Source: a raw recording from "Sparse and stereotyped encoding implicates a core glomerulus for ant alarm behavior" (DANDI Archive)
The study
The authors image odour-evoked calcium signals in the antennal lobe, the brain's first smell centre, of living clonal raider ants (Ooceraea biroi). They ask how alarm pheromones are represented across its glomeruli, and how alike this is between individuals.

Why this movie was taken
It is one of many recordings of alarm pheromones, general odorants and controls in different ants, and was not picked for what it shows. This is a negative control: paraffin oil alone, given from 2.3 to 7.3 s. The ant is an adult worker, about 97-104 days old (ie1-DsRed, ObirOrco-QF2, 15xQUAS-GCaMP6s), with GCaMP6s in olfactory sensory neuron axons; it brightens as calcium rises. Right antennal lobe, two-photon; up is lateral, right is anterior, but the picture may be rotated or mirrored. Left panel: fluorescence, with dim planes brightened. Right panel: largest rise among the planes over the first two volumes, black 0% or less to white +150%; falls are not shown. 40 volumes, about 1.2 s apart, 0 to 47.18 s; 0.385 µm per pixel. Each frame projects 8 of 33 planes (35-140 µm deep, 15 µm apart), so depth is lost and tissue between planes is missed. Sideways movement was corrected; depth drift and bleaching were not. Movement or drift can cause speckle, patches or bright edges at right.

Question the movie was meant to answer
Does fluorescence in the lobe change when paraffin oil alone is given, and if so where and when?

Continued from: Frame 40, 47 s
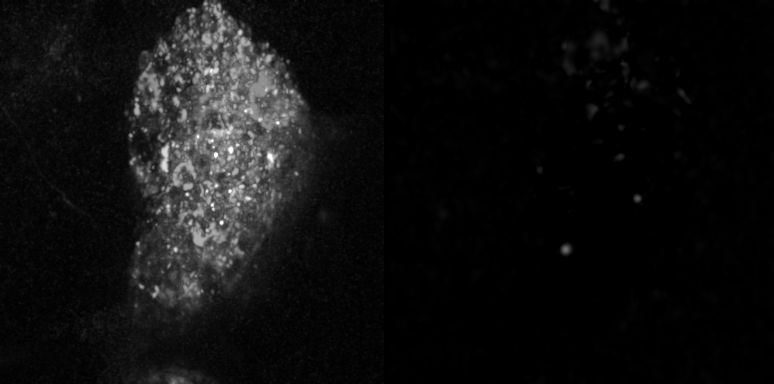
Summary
Olfactory sensory neurons send axons from the antenna into glomeruli of the antennal lobe. In insects generally, each glomerulus collects neurons sharing a receptor, so an odour should raise calcium in a fixed set of terminals and brighten GCaMP6s there, without altering anatomy.

Here the labelled terminals rest at 0 s. As oil delivery begins, the lobe appears to shift in depth (2–4 s), realigns at 5 s, and shifts the opposite way at 6–7 s as delivery ends. By 10 s the anatomy again matches baseline and most apparent rises have gone. The lobe then keeps swinging between the two sides without oil: displacements like the first recur at 11–12, 15–18, 38–39 and 46 s, and opposite ones near 13, 19, 23 and 28 s. The rises mostly come and go with these swings, so movement explains most of them. Beneath them, slow drift hides the thin posterior fibre from about 19 to 30 s, and the lobe dims by about 15% in the first 20 s, then holds steady. One medial punctum behaves differently: it appears at 39 s and stays to the end whatever the depth.

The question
Paraffin oil evokes no clear, sustained calcium rise in the lobe's sensory terminals. Apparent rises do occur during delivery, scattered at 2–4 s and strongest in anterior neuropil at 7 s, but they fade within one or two volumes as the anatomy moves back. Similar patterns recur long after the oil, and puncta outside the lobe also brighten at 6–7 s.

True responses look different. Four of five companion recordings of alarm pheromones show clear glomerular rises, which begin at 5–8 s and outlast the pulse by more than ten seconds. In the same ant, 4-methyl-3-hexanol raises one anterior glomerular region by about 225% at 10 s. The 7 s anterior patch overlaps that region, but here the region rises only about 13%, falls to about 1% at 8 s and shows nothing at 10 s.

The movie therefore answers well for strong, lasting responses: there were none. A weak or brief one could be hidden at 6–7 s by movement or later by dimming, falls in calcium are not mapped, and this is one trial.

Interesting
1. The brain moves in irregular swings, some lasting one volume and others several (15–18 s). Muscle contraction or haemolymph pumping could drive them; such preparations are also perfused with saline (PMC11265976), whose flow might push the brain. The first shift may be linked to delivery, because three of five companion recordings also show an unusually large step at that volume. Movement is likely, its cause unknown. Filming the ant while imaging the DsRed reference quickly, with and without valve switching, would test this.

2. A medial punctum is absent at 38 s, appears at 39 s with little change around it, and stays roughly 50–70% above baseline to 47 s through further depth changes. Misalignment explains it poorly. It could be sustained calcium in one varicosity or a bright particle that moved into place (low confidence in either). Finely spaced planes, normalised to a calcium-insensitive label, would separate these.

3. Many bright central puncta recur from 8 to 47 s when similar depths are in view. They could be varicosities rich in GCaMP6s or calcium, or indicator aggregates in these roughly 100-day-old workers. Their recurrence is fairly certain, their identity is not. Synaptic and lysosomal staining, and comparison with younger ants, would help.

